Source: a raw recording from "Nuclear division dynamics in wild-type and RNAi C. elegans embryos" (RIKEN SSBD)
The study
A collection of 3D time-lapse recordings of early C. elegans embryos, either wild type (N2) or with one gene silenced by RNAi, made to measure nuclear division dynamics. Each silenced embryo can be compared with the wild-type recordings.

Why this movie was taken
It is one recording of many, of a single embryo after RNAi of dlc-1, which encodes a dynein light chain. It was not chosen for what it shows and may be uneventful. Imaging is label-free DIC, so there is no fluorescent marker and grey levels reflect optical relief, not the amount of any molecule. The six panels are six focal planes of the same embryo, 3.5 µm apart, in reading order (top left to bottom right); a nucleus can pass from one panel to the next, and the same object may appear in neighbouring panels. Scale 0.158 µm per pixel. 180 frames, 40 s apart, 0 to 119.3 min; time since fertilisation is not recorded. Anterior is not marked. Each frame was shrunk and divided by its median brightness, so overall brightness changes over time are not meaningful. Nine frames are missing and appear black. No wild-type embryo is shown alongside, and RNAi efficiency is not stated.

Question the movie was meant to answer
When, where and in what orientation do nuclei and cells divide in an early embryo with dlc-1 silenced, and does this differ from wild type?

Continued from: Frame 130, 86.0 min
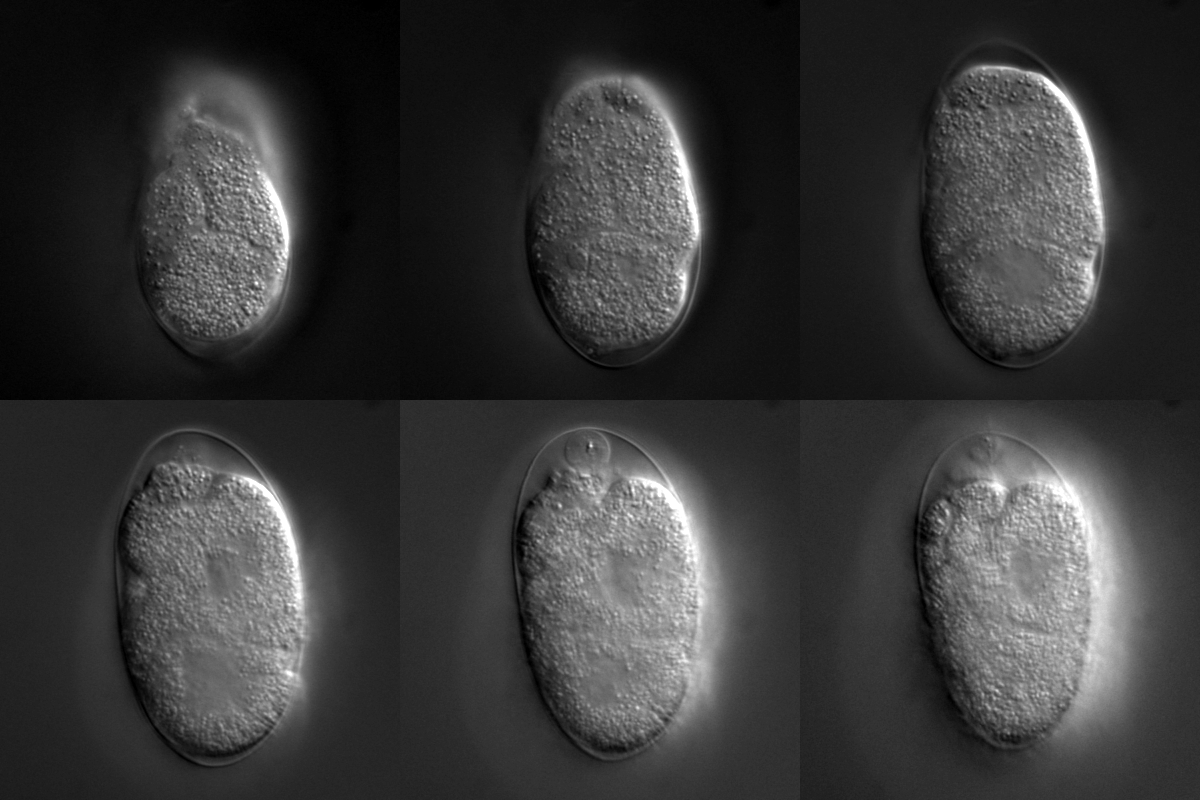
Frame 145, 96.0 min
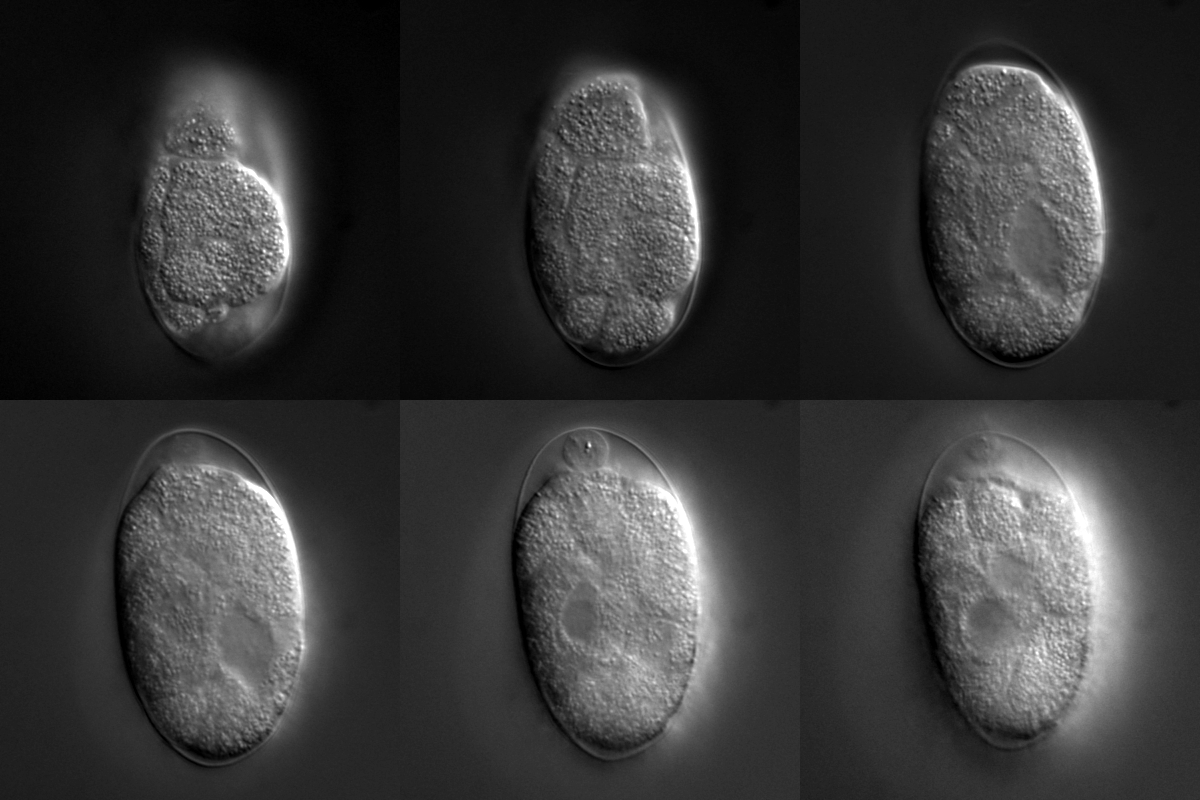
The embryo leaves its fourth mitosis with re-forming nuclei and a more extensively partitioned surface. In the deepest plane, the anterior yolk-free area elongates lengthwise by 88.0 min beside a boundary that extends inward from the cleft below the polar body. It resolves into two areas by 92.6 min. The posterior one becomes a compact disc by 94.6 to 96.0 min, a nucleus about 15 min after breakdown, while the other stays less defined. This fits chromosome separation along the long axis, although DIC cannot show chromosomes. A larger nucleus swells beside the opposite flank in the third and fourth planes.

Several furrows now act together. The uppermost plane pinches off a small anterior lobe by 94.6 min, and boundaries outline posterior and flank parts in the upper planes by 96.0 min. The deep clefts instead reshape into a shallow anterior lobe, and the transverse boundary is hard to trace there. Several asters probably guide this cortex, but the compartments may be open below and some may lack nuclei.

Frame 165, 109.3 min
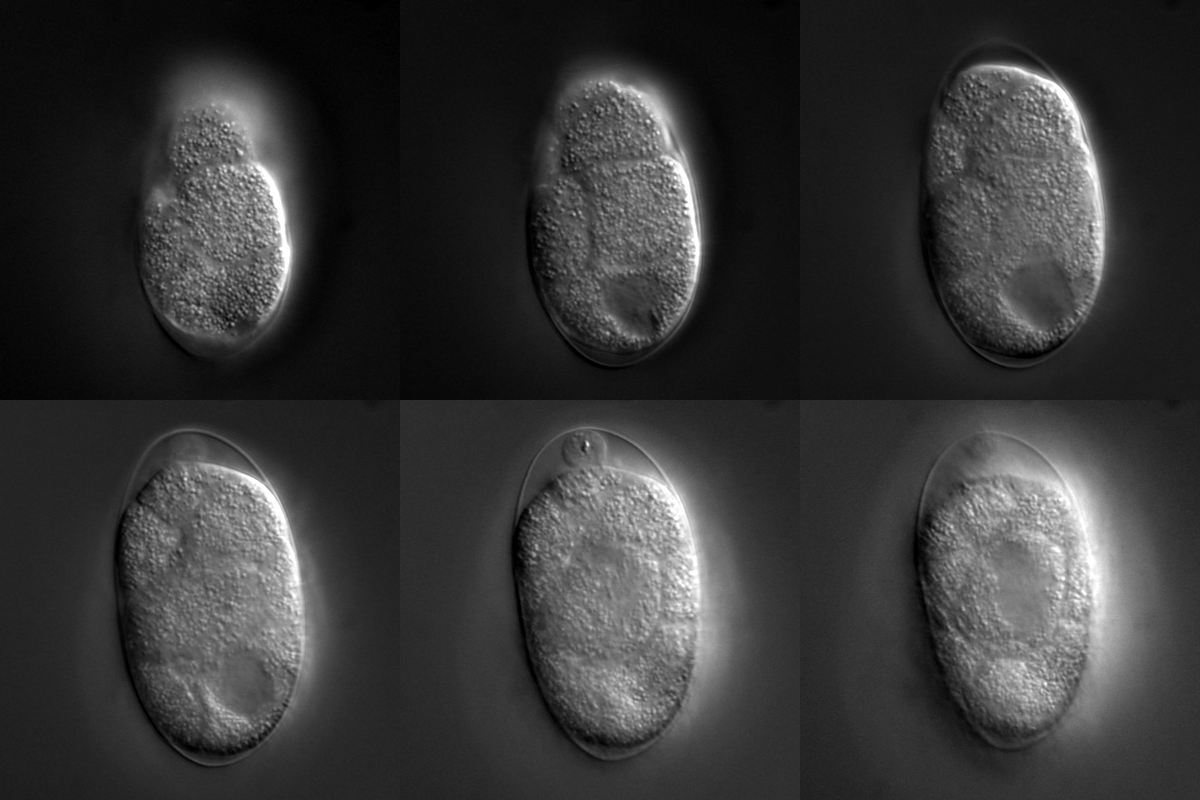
The embryo's nuclei are now apparently falling out of step. In the deepest plane, the ill-defined anterior area becomes a second clear nucleus by 102.6 min and presses against its posterior neighbour by 104.6. The border between them thins from about 106 min and then disappears, leaving one ragged oval yolk-free area by 109.3 min that extends diffusely into the fifth plane. This is probably envelope breakdown entering a fifth mitosis, about 28 min after the last, though nuclear fusion is possible. Their re-formation as neighbours fits sister chromosome sets separated too little, with no lasting cell boundary between them.

The large upper nucleus instead shifts posteriorly and stays well bounded. Earlier breakdowns were nearly simultaneous, so this lag suggests that it occupies a compartment with its own cell-cycle timing, although shared cytoplasm can also cycle in waves.

The cortex keeps some furrows. The anterior lobe's transverse boundary, first clear in the upper planes, can be traced through the fourth and fifth and just in front of the deep nuclei by about 101 to 104 min, so this lobe may be nearly closed off; the line is fainter in depth by 109.3 min. A lengthwise flank boundary persists, and the posterior surface folds smooth out. Full closure remains unproven, and the anterior lobe shows no clear nucleus.

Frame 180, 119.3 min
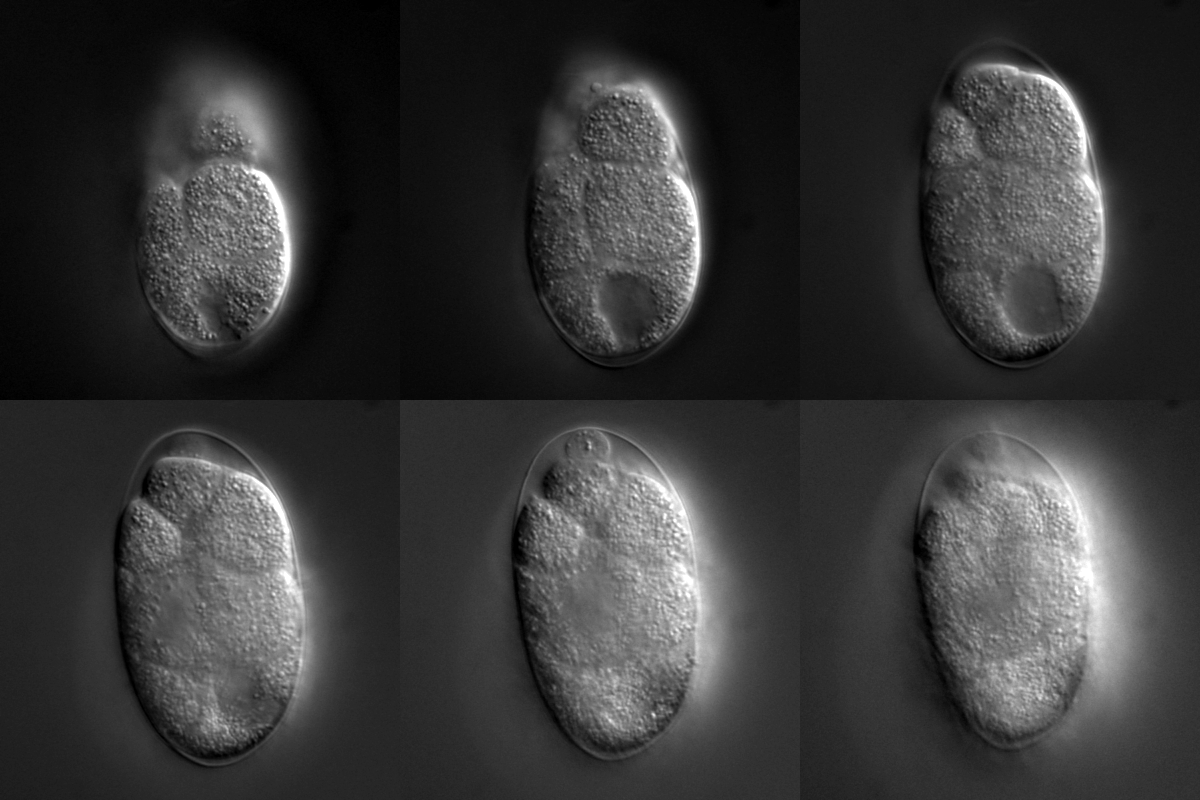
The embryo carries its deeper mitosis into a fifth round of furrowing while the upper posterior nucleus stays in interphase. In the deepest plane the ragged yolk-free area persists to about 116 min, then blurs and extends toward the anterior by 117.3 to 119.3 min, probably as spindle and asters reorganise, though DIC shows no chromosomes. Clefts around the anterior lobes sharpen in the third plane by about 111 to 113 min, five to six minutes after breakdown, and cut into the fourth and fifth by 118 to 119 min, leaving several granular lobes around a yolk-free centre. Furrowing on this schedule favours mitosis over the nuclear fusion I left open, and several asters probably place these clefts.

The upper nucleus instead becomes rounder and keeps a sharp border to the end. A lag of at least 12 min strengthens the case for a separate compartment, although slow local cycling in shared cytoplasm remains possible.

The recording ends with nuclear cycles continuing but division disordered. Whether the new clefts close, and whether every lobe has a nucleus, is unresolved; without a measure of knockdown, linking this to dlc-1 loss remains an inference.

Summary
In a one-cell *C. elegans* embryo, dynein pulling on microtubules normally brings the pronuclei together and centres them, and the spindle then positions the cleavage furrow. Here the maternal nucleus, apparently with a smaller companion, moved 5 to 6 µm toward mid-cell (0 to 2.0 min), while the paternal pronucleus stayed near the posterior cortex. They entered mitosis apart, the paternal one by 2.0 min and the maternal by 2.7 min. The first furrows regressed, leaving one cell with nuclei clustered at the probable posterior end (22.0 min). The nuclear cycle continued, with apparent envelope breakdowns near 23, 46 and 78 min and another, in the deeper nuclear area only, near 107 min. Furrows followed about five to six minutes after most breakdowns, probably guided by several asters, some apparently separate from nuclei (46 to 52 min). The second partition looked sharp at 36.7 min but faded by about 44 min. After the third mitosis the nuclei lay nearer mid-cell, and boundaries subdivided the cytoplasm (76.0 min), though the lengthwise one later receded. By 119.3 min clefts divided the anterior half into lobes, while the upper posterior nucleus remained in interphase.

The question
The movie answers partly. It shows when nuclei break down and re-form, and roughly where: near the posterior cortex at first (8.7 to 22.0 min), then closer to mid-cell (60.6 to 76.0 min). Furrow positions and reopening are clear (8.7 to 22.0 and 28.7 to 44.7 min), but no complete cell division is proven. Spindle orientation is only inferred, because DIC shows neither chromosomes nor poles: yolk-free areas separated lengthwise in the second mitosis, from about 18 to 22 µm apart (28.0 to 30.0 min), and again at 88 to 96 min. Two wild-type recordings from the same collection, also starting shortly before first mitosis, show joined central pronuclei, two complete nucleated cells by about 6 min and four cells by about 22 min, so unmet pronuclei and failed cleavage are clearly abnormal. Without knockdown measurements or replicate embryos, attribution to dlc-1, and to dynein specifically, remains inference.

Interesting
1. Yolk-free areas moved inward during the second and third mitoses (24.0 to 28.0, 46.7 to 53.3 min), although the pronuclei had not met. Residual dynein could centre mitotic asters, but myosin-driven cytoplasmic flow also moves centrosomes late in mitosis when dynein heavy chain is depleted (PMC10627822). The movement is fairly certain, the cause is not. Image tubulin and centrosomes, and deplete dlc-1 with and without non-muscle myosin nmy-2.

2. The upper nucleus stayed bounded at least 12 min after the deeper one apparently broke down (about 107 to 119.3 min). A closed compartment, or a slow mitotic wave in shared cytoplasm, could explain this. Confidence is moderate. Use a membrane marker with labelled histone, and photoactivate a cytoplasmic protein to test for bridges.

3. One polar body was unusually large, and two apparent maternal nuclei of different size moved posteriorly together (0 to 2.0 min), perhaps from faulty meiosis; failed second meiotic division can leave several maternal pronuclei (PMC2991249). Confidence is moderate, since the second area is small. Film meiosis in utero with labelled histone and tubulin, and count the maternal pronuclei.

